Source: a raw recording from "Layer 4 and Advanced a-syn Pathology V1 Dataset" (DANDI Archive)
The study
Alpha-synuclein preformed fibrils, which seed Lewy-like aggregates, were injected into mouse primary visual cortex (V1). Neuronal calcium was then imaged there in vivo, in layer 4 at 3-6 months and in Thy1-jRGECO1a mice at 11-13 months.

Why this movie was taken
It is one of many recordings made to follow V1 activity, here at the advanced stage. Live Thy1-jRGECO1a mouse 1232, 11 months after injection; the file does not say whether it received fibrils or was a control. The run is labelled DG, read as drifting gratings; stimulus times are not stored. Two-photon imaging of jRGECO1a, a red calcium indicator in excitatory neurons, brighter when they fire; it does not label aggregates. Left: fluorescence, fixed contrast. Right: the same field as dF/F above each pixel's 30th percentile, 0% black to +85% white; fine speckle is noise, embossed edges are tissue motion. Clip 0-59.6 s, 150 frames, 0.4 s apart, from the middle to later part of a 150 s run (raw frames 758-1357 of 1500, 10 Hz). Four raw frames averaged per frame, rigidly aligned (shifts up to 7 px), smoothed in time and space, so brief events are blurred. Scale unknown; may be rotated or mirrored.

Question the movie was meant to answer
Which cells or spots, if any, change in calcium signal during the run, when, and are the changes isolated or shared across the field?

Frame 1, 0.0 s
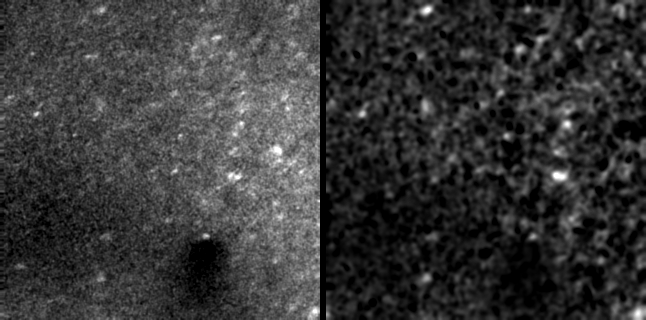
This is visual cortex in a living mouse, where excitatory neurons expressing jRGECO1a fire on top of a dense neuropil of their own dendrites and axons. Spikes open voltage-gated calcium channels, calcium binds the indicator and fluorescence rises quickly; in Thy1-jRGECO1a mice it then halves within about 0.1-0.2 s of the last response (PMC6181368), so a signal lasting a second or more needs continued firing or another cause. In healthy V1, drifting gratings drive orientation-tuned cells selectively, so cellular activity is normally sparse. Alpha-synuclein aggregates could alter that by damaging synapses or changing excitability, but this animal's treatment is unknown and aggregates are unlabelled, so pathology cannot be read from this field.

At this moment a few small structures hold calcium-like signal above their own baseline, and the neuropil everywhere is also raised, by about 13%, so the field is not at rest. The strongest structure is a compact pair of spots, with weaker ones strung in a rough line beyond it; isolated spots elsewhere are also raised. Their small size and alignment suggest pieces of dendrite or axon crossing the plane, perhaps of one neuron, though small cell bodies cannot be excluded without a scale. One frame cannot tell whether the shared neuropil rise is calcium or an unusual tissue depth. The dark round gap is probably a blood vessel or its shadow, which holds no indicator.

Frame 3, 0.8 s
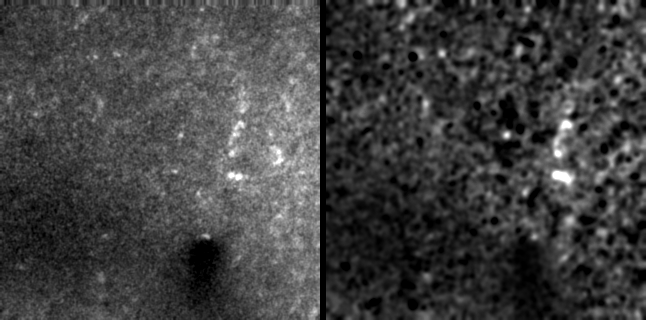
A process, or a few neighbouring ones, gains calcium-like signal on top of a neuropil rise shared by the whole field. The upper beads of the line brighten by 0.4 s and more by 0.8 s, when a curved stretch between two of them fills in, and the compact pair strengthens and widens alongside. The beads may belong to one neurite weaving through the plane, probably a dendrite or varicose axon. They rise together with no resolvable travelling front, as expected if spikes spread through a neurite within milliseconds, and a rise building over 0.8 s would suggest repeated firing, although smoothing stretches the onset.

The neuropil climbs meanwhile from about 13% to 18% above baseline in every quarter of the field. Shared synaptic input, for example during arousal or running, could do this. However, many small points fall below their own baseline as dark specks at the same moment, which points to an altered tissue depth, and beads lying at that depth would brighten without firing. Real calcium and displacement therefore cannot be separated here, for the beads or for the neuropil. A separate small spot beside the line also rises, while some isolated spots elsewhere fade.

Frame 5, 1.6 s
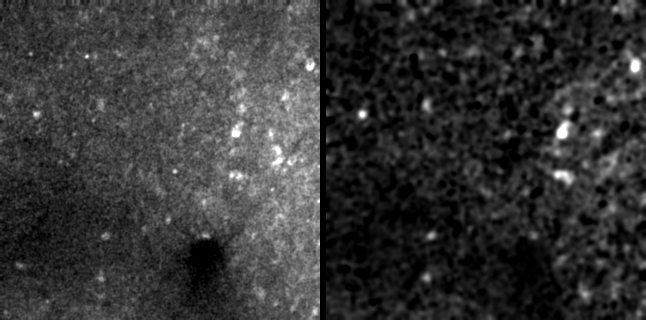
The beads along the line no longer change together. The lower bead fades, the compact pair dims, and the upper signal contracts toward its lower end, where the bead brightens. This weakens my earlier reading of one neurite firing repeatedly along its length: the lower bead could belong to a different cell and have cleared its calcium. An axial tissue movement is at least as likely, since an oblique neurite would then present a different stretch to the focal plane.

Two distant spots also brighten: one near the field edge beyond the line rises by 1.2 s and strengthens by 1.6 s, and one on the opposite side becomes strong only at 1.6 s. They may be separate neurons or processes firing. However, many small points sharpen at the same moment and the bright two-lobed structure near the line changes shape, so a focus shift probably contributes. The neuropil is falling from its shared peak, from about 18% to 11% above baseline across most of the field. Indicator clearance after shared input or the return toward the usual depth could both lower it; the spots that brighten while it falls are not simply following it.

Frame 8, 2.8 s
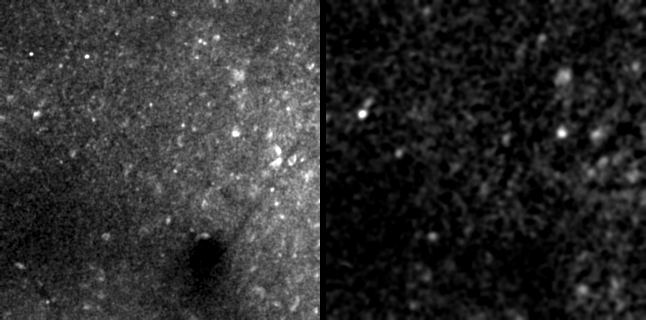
The calcium-like signals in the line of beads and compact pair now fade, but the tissue is moving through focus, so this is weak evidence that the neurons have stopped firing. Little changes until 2.0 s. By 2.4 s the pair has dimmed and the strongest bead has rounded up; by 2.8 s the pair is gone and the bead is smaller. The spot near the field edge also declines. Indicator clearance could give such a fall, yet many fine points regain most of their contrast across the field at the same time and nearby bright structures change outline, which clearance cannot explain.

A broader patch emerges above the bead by 2.4 s and strengthens by 2.8 s. It may be a dendrite or cell becoming active, or simply one entering focus. The sharp points are probably jRGECO1a trapped in lysosomes, where it is fluorescent but does not respond to calcium (PMC4846379); age-related lipofuscin is possible too. That makes them useful markers of depth. The distant spot on the opposite side stays bright throughout, longer than a single spike would last. The shared neuropil elevation keeps shrinking, to about 6% by 2.8 s.

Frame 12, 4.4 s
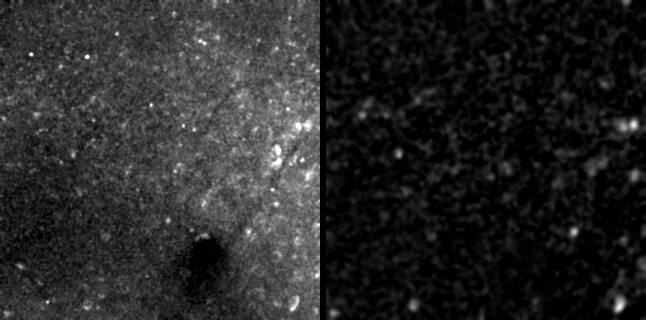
Activity, or at least what the focal plane catches of it, passes from one set of small structures to another while the shared neuropil signal eases from about 8% above baseline to near it. The last bead of the line loses most of its signal by 3.2 s. The broader patch above it holds until then and is nearly gone by 4.0 s. The distant spot on the opposite side fades more gradually, ending its prolonged rise by 4.4 s; with this indicator, so slow a fall implies continued firing or a slow change of focus.

Meanwhile two adjacent spots near the field edge brighten, the outer one first by 4.0 s, the inner one by 4.4 s. They may be parts of one active process, but their stagger means they need not share a source. A spot beside the dark gap and another near the field corner also rise. The sharp points are almost back to their steady contrast, so the tissue is settling at its usual depth, although the bright structure nearby still changes from a crescent to two rounded lobes and some newcomers may have just entered the plane. These local changes are staggered, unlike the neuropil, which moves as one.

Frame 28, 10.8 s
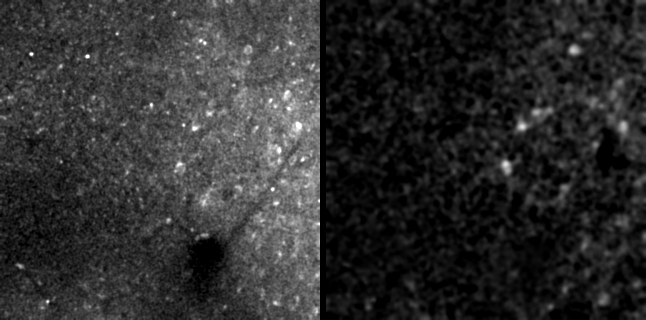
The neuropil now rises and falls across the whole field, probably as dendrites and axons gain and lose calcium together. It drops about 7% below baseline at 5.2-5.6 s and 9% at 9.6 s, and is 4-6% above it by 8.4 and 10.8 s. The sharp points, probably indicator trapped in lysosomes, keep their contrast within a few per cent through both dips, whereas a depth shift or absorption by haemoglobin should dim them too. In other V1 recordings, neuropil responses to gratings are strong, reliable and shared over long distances (PMC5519560).

A central cell rises in both upswings, peaking near 6.8 s and strong again by 10.8 s, ring-like in the fluorescence; it is probably a small soma whose nucleus excludes the indicator. A bead of the earlier line follows another timing: it brightens at 4.8 and 9.2 s, about four seconds apart as after its rise at 0.8 s, and during the dips rather than the peaks.

The two-lobed structure and the spot beyond it are bright at 6.4-7.2 s. The body is below baseline by 10.8 s although sharp points beside it are unchanged, so falling calcium is as plausible as a small change of depth. A second ring-like cell appears farther off.

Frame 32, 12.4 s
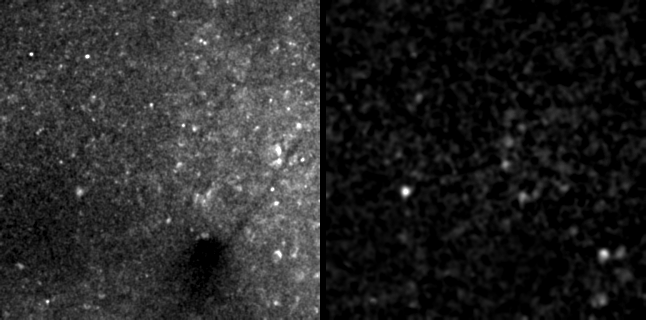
A central cell probably ends a burst just as the shared neuropil signal subsides. The cell strengthens from 11.2 to 11.6 s, its second strong rise, and then fades over about 0.8 s, as expected once firing stops and the blurred signal clears. Faint streaks beside it rise and fall with it and may be its dendrites. The sharp points stay steady throughout, so this cell is a good candidate for real firing; the neuropil peaks at about 8% above baseline at 11.2 s and is back near it by 12.4 s.

The two-lobed structure returns to baseline by 12.0 s and is brighter by 12.4 s, while the farther ring-like cell fades out of the fluorescence. A small change of depth may contribute, because fine texture is slightly altered around 11.2 s, but a large shift would have dimmed the sharp points.

As the central cell fades, an isolated spot on the opposite side and a crescent-like body near the field corner appear at 11.6 s, strengthen by 12.0 s and persist. They are probably neurons firing at other times, not one synchronous burst. Shared neuropil activity and individual cells therefore overlap only partly here.

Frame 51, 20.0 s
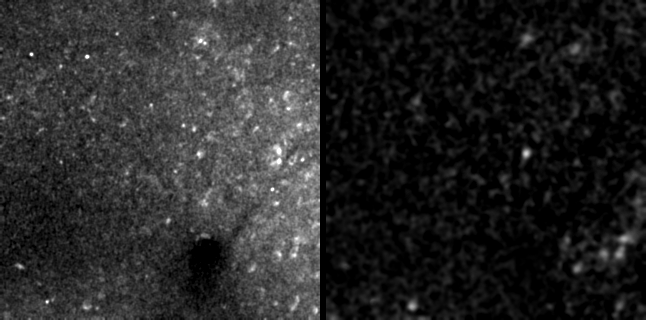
Different small cells or processes take turns to carry a calcium signal, and the central cell probably fires a third burst. It is weak at 13.6 s, bright in the fluorescence itself at 14.4-14.8 s and gone by 16.0 s, after its peaks at 6.8 and 11.6 s. Faint beads line up beyond it, so it may be a soma or thick dendrite firing with its neurite. The sharp points stay steady, which favours real calcium entry.

The bead of the first line also returns at 13.2 and 17.2 s, so it has risen every four seconds or so since the start. Such regular timing suggests a cell driven by each repeat of a stimulus, though stimulus times are unknown. It rises as the neuropil dips to about 4% below baseline, so its timing differs from that of the shared signal.

The isolated spot on the opposite side fades gradually and is lost by 16.0 s, which suggests repeated firing. Brief signals near the dark gap follow, then near-quiet at 17.6 s. A spot at the field margin brightens near 19.2 s, and by 20.0 s a compact central spot and a cluster near the field corner are raised. The cluster could be neighbouring neurons active together.

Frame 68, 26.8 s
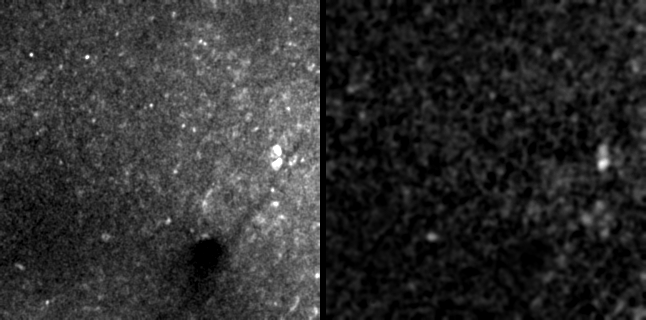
A brief local calcium rise near the dark gap gives way to a longer one in the two-lobed structure, while the neuropil keeps swinging as a whole. The compact spot above the gap is bright in the fluorescence itself by 22.4 s, with a smaller spot just below it, and nearly gone by 23.2 s. That suits a short burst in one cell or process. The earlier central spot and corner cluster have largely faded by then. The bead of the first line rises again at 21.2 and 25.2 s, keeping its four-second rhythm.

The two-lobed structure rises modestly at 22.4 s, then mainly in its lower lobe at 23.2 and 24.4 s; both lobes are strong at 26.8 s. It keeps its two lobes and the sharp points stay steady until 26.4 s, so repeated firing is plausible here. The unequal lobes may be two neighbouring cells or parts of one. Its dip at 25.6 s coincides with a shared neuropil dip of about 5% at unchanged depth, so its activity may partly follow that of the surrounding processes. By 26.8 s the neuropil stands 13% above baseline, but the sharp points begin to lose contrast, so the last part of this rise may include movement.

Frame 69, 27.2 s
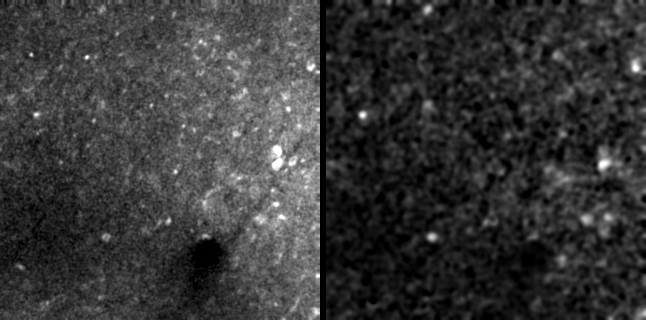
The whole neuropil brightens within 0.4 s as several separate structures appear, but the tissue has also changed depth, so shared firing and movement are entangled. Neuropil reaches about 15% above baseline in every part of the field, one of its largest rises so far. Several sharp points that had been steady lose intensity at the same moment, which calcium entry would not explain. A state change such as running or arousal could cause both: in V1, running displaces the focal plane by microns and also raises visual responses (PMC7318612). No behaviour is recorded here, so this is a guess.

A spot near the field edge and another on the opposite side become strong in the fluorescence itself, while a faint curved process, probably a dendrite or axon, emerges between the two-lobed structure and the dark gap. The two-lobed structure keeps its lower signal while the upper lobe fades. Two cells clearing calcium differently could do this, but so could a tilted structure moving through focus. The spot beyond the dark gap, already raised at 26.8 s, persists through the shift and is a somewhat better candidate for sustained calcium.

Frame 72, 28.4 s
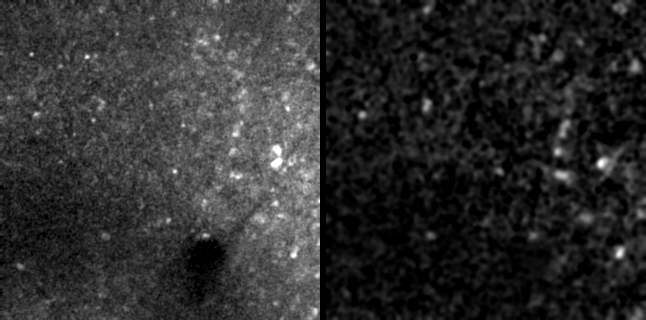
A chain of small structures beside the two-lobed body gains signal while the tissue stays displaced in depth, so calcium entry and a new focal position are hard to separate. Little changes at 27.6 s. By 28.0 s the curved process is fading and a compact spot beyond the dark gap has appeared. By 28.4 s three beads stand out in a rough line, also faintly in the fluorescence. They lie where the line of beads was at the start, and the fine texture across the field again resembles those first seconds, so the beads probably mark a depth the tissue has revisited. Their near-joint rise would also suit a firing neurite.

The field-edge spot and the opposite-side spot, both steady until 28.0 s, weaken together at 28.4 s as the neuropil dims from about 15% to 7% above baseline. A straight streak appears beside the lower lobe, along the dark vessel-like line, suggesting displacement. The lower lobe itself stays bright throughout, so sustained calcium or a lasting positional offset remains possible. The falling neuropil signal could be shared calcium clearing, but while the sharp points remain dim it cannot be assigned to calcium alone.

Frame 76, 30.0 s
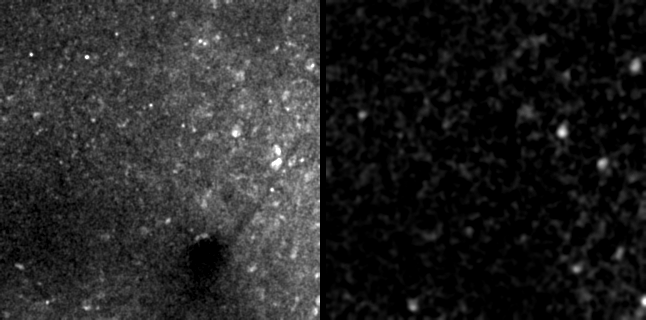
The chain beside the two-lobed body is brightest exactly when the tissue is most displaced, so much of its rise probably comes from depth. Its three beads strengthen together at 28.8 s and a fainter fourth joins beyond the upper one. The sharp points are then at their dimmest of this episode, about two thirds of their usual contrast, and they recover most of it by 30.0 s as the chain disappears. One dendrite or axon filling during a burst could still add to it. The middle bead lies where the bead with the four-second rhythm sits, and 28.8 s is close to its expected time, so that bead at least may be firing on schedule.

The decline is uneven: the lowest bead fades by 29.2 s, the middle one by 29.6 s, and only the upper persists at 30.0 s, as a rounded spot. A tilted neurite sliding out of the plane would fade bead by bead in this way; calcium clearing at different rates in each segment is less likely, because this indicator falls within tenths of a second. The opposite-side spot also fades and a few isolated spots emerge, while the neuropil returns to baseline.

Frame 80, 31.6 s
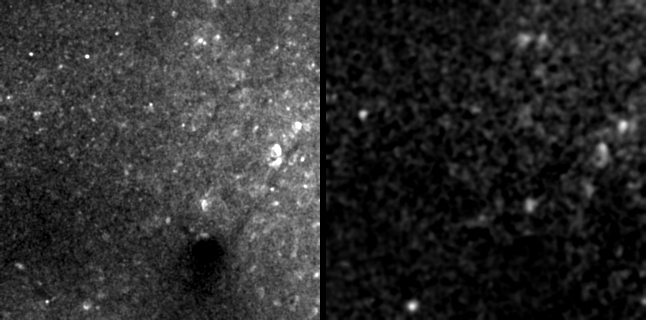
The set of structures carrying a calcium-like signal turns over again as the tissue settles at its usual depth. The rounded spot left from the chain holds through 30.8 s, is almost gone by 31.2 s and disappears from the fluorescence by 31.6 s. Clearance could follow a burst this way, but the field-edge spot fades too, and both lay with the displaced plane. The two-lobed body expands, merges and ends ring-like around a dark centre. That could be a soma with an indicator-poor nucleus, so its lobes may be one cell, though two adjoining cells remain possible.

A spot beyond this body appears by 31.2 s and strengthens by 31.6 s, as one above the dark gap becomes compact and bright. Either could be firing; the sharp points have regained nearly all their contrast, so focus explains these later rises less well. Two distant isolated spots persist throughout, making a lasting signal plausible there.

Neuropil rises from about 1% below baseline at 30.4 s to 6% above it by 31.6 s, mostly away from the gap, while the sharp points hardly brighten. Shared calcium in dendrites and axons is therefore the better reading.

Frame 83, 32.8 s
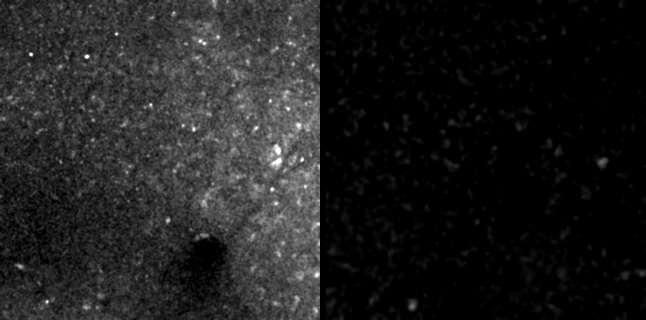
The local calcium signals fade one after another, then the whole neuropil dims, probably because shared dendritic and axonal activity subsides. Neuropil falls from 6% above baseline at 32.0 s to 5% below it at 32.8 s, while the sharp points keep their contrast; depth, illumination or blood absorption should have changed them too. This resembles the earlier dips at 5.6 and 9.6 s.

The spots beyond the two-lobed body and above the dark gap weaken by 32.0 s and are nearly lost by 32.4 s, as expected when brief firing ends and the indicator clears. The ring-like body becomes two distinct lobes again. Since the depth looks stable, its lobes may differ in activity, or a small displacement may redraw its outline; the ring is therefore only weak evidence for a single soma.

The lower lobe outlasts its neighbours, strengthening at 32.0 s and still raised at 32.8 s, so sustained calcium is plausible there. Of the two distant spots I called lasting, one is gone by 32.4 s; only the other persists, weakly by 32.8 s.

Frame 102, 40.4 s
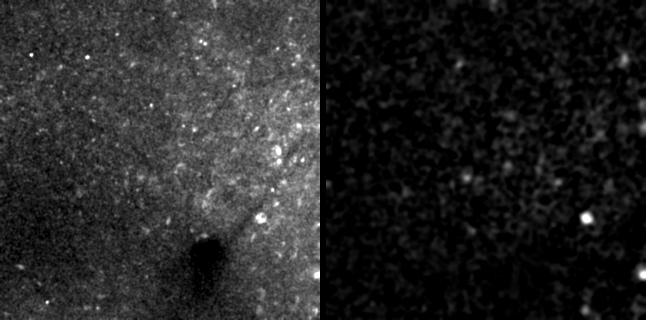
Several cells probably fire in turn around the vessel-like shadow and field centre. The structure just above the dark gap starts to rise near 38.0 s, is bright in the fluorescence itself at 39.2 s, and is lost by 40.4 s. Its position matches the transients above the gap at 13.2 and 22.4 s, so one cell or dendrite may be firing repeatedly there. The central cell active earlier also rises weakly at 35.6 and 39.2 s, and the rhythmic bead returns at 33.2 and 36.8 s.

By 40.4 s a compact body beside the shadow roughly doubles in brightness. It was visible at 35.2 s, soft and ring-like, with a smaller rise, and lies where a spot brightened around 27.6 s. The two-lobed body changes shape too, but sharp points stay steady. That favours real calcium entry, probably in a soma whose nucleus excludes the indicator.

A field-edge spot stays raised from 36.8 s while the neuropil sinks to 8% below baseline at 37.6 s and recovers to 4% above it by 39.6 s, so its activity is not tied to the shared signal. The neuropil swing at stable depth is probably a field-wide change in calcium, on which these local bursts are superimposed.

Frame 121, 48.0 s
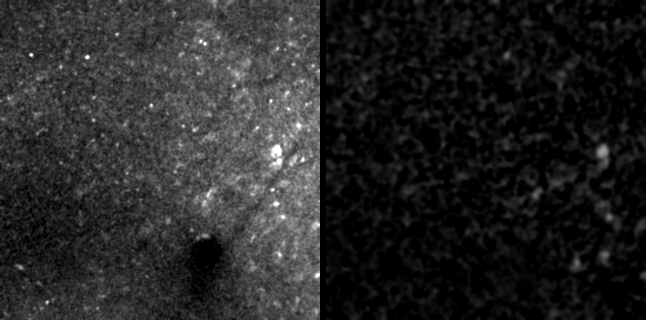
The compact body beside the vessel-like shadow probably fires twice, four seconds apart. It falls to a faint ring by 41.6 s, as a soma clearing calcium would, is not raised at 42.8 s, and is bright again in the same place at 44.0-44.4 s before fading by 45.6 s. The sharp points stay steady, so repeated focus shifts are unlikely. The spacing matches the bead's rhythm, which continues at 40.8 and 45.2 s; a repeating stimulus could pace both.

At 42.8 s the central cell seen at 6.8, 11.6 and 14.4 s is bright again, with weaker spots around it that rose with it before. These are probably its neurites or neighbours sharing input. The field-edge spot, raised since 36.8 s, is lost by 42.8 s.

The neuropil rises to 5% above baseline at 44.0-44.4 s and drops 8% below it at 46.0 s without a change in the sharp points, so shared calcium is again more likely than an optical swing. An elongated process above the gap, probably a dendrite, and two isolated spots stay raised through that dip, showing local activity against the shared trend. By 48.0 s the process weakens as the two-lobed body brightens.

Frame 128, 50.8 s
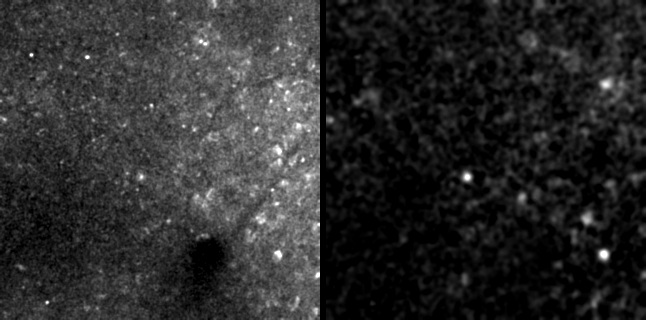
Calcium-like signals pass through several small cells or processes in staggered order, after a near-quiet moment at 48.8 s when the two-lobed body has returned to baseline. By 49.6 s the structure above the dark gap, a small neighbour and a field-edge spot are raised. The first fades gradually through 50.8 s, which implies tapering firing, while the field-edge spot is bright until 50.0 s and then falls quickly. The rhythmic bead rises once more at 49.2 s.

A second cell near the field centre, distinct from the one active at 42.8 s, is weak at 50.0 s and then strengthens over the next 0.8 s in the fluorescence itself. Two sharp points farther out stay steady, so repeated firing of a small soma or process is plausible; weaker rises occurred in the same place at 40.0, 44.4 and 47.2 s. A spot beyond the vessel-like shadow and another past the two-lobed body also build from 50.4 s. The two-lobed body shrinks and local texture changes slightly, so a small depth change may add to these. Neuropil stands about 4-6% above baseline from 49.6 s, a modest shared elevation that does not follow any one cell.

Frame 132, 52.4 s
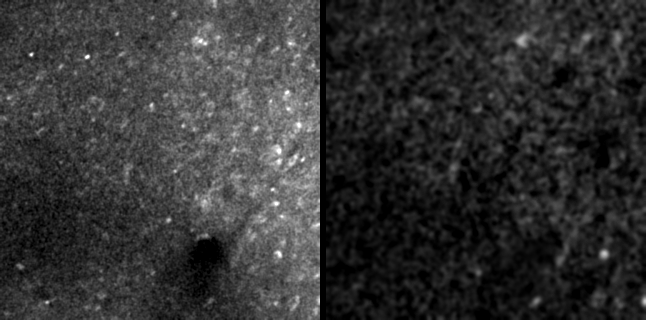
The second central cell probably stops firing and clears its calcium. It is dimmer by 51.2 s, barely raised at 51.6 s and lost by 52.0 s, while the sharp points farther out stay bright. That decline at fairly stable focus strengthens the case for a real burst. The spot past the two-lobed body fades on a similar course, although nearby texture shifts too.

The body beside the vessel-like shadow, bright at 40.4 and 44.4 s, rises a third time with a small companion through 51.2-51.6 s, then fades by 52.0 s, perhaps as parts of one active cell. The bright spot beyond it holds until 52.0 s. A broader, soma-sized patch near the far field edge rises slowly and persists, so its signal is not locked to the others.

By 52.4 s the bright spot weakens, faint ring-like outlines appear and neuropil climbs from 6% to 11% above baseline across the field. The sharp points begin to lose contrast, so a depth change is starting and that spot's loss need not mark silencing. The neuropil rise is too broad to come from one cell; shared input, perhaps with arousal that also moves the tissue, is as plausible as the depth change itself.

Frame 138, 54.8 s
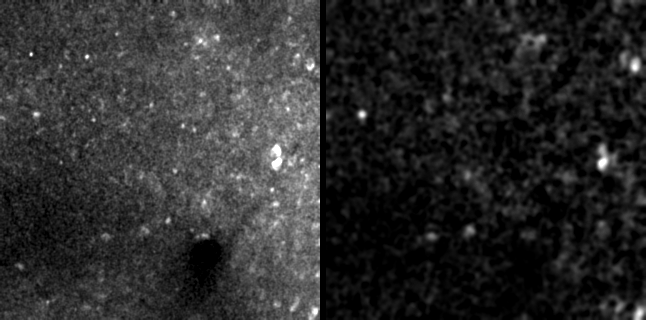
The tissue moves further from its usual depth, during another large shared neuropil rise. Neuropil peaks about 16% above baseline at 52.8 s and declines to 6-8% by 54.8 s, while the sharp points keep dimming to about 70% of their contrast at 54.0 s before partly recovering. The fine texture again resembles the first seconds and 28 s. Those episodes also paired displacement with raised neuropil, which would suit bouts of running or arousal, though no behaviour is recorded.

The two-lobed body starts below its baseline, recovers by 53.2 s and is strong from 54.0 s, mainly in its lower lobe. Displacement probably explains much of this. A faint process reaching from the upper lobe at 53.6-54.0 s could be its dendrite, and added calcium entry cannot be excluded. The compact body that peaks at 53.2 s and fades by 54.4 s is the rhythmic bead, on its four-second schedule, so real firing is likely there.

Near the field edge, the signal passes from one spot to its outer neighbour between 54.0 and 54.8 s, more like a tilted structure shifting than conduction, which would be far faster. The isolated spot on the opposite side, raised from 52.8 s, lasts throughout, but it also appeared in the earlier displaced episodes.

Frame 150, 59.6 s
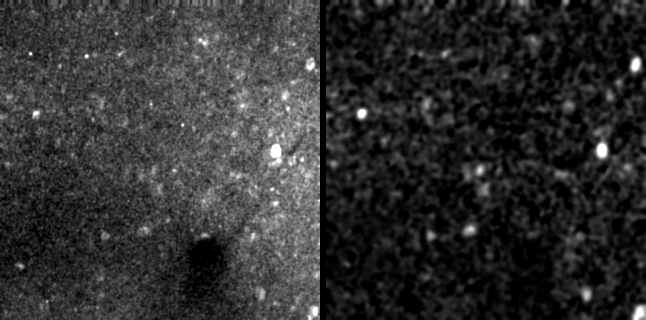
Tissue displacement probably drives most of the joint changes here, with the second central cell the better candidate for firing. The two-lobed body, field-edge spot and opposite-side spot are bright through 55.6 s, weaken by 56.4 s and are nearly lost at 57.2 s as the body stretches out. The field-edge spot returns strongly by 58.0 s and the opposite-side spot by 59.6 s. Such linked cycles suggest a shared depth.

The central cell peaks at about 56.0 s, dips, then peaks again at 58.0 s, out of step with these; two short bursts are plausible. The rhythmic bead rises at 57.2 s, its fifteenth return at four-second spacing, so at least one structure keeps responding on schedule through the movement.

At 58.8 s the steady sharp points lose more than half their contrast and a pair appears between gap and two-lobed body, gone by 59.6 s, when the body is one rounded lobe. The pair sits where the compact pair was at the start, so the tissue has probably returned to that depth. Neuropil rises with it to about 11% above baseline, the same pairing of displacement and raised neuropil as before; shared calcium is possible but cannot be separated from depth here.

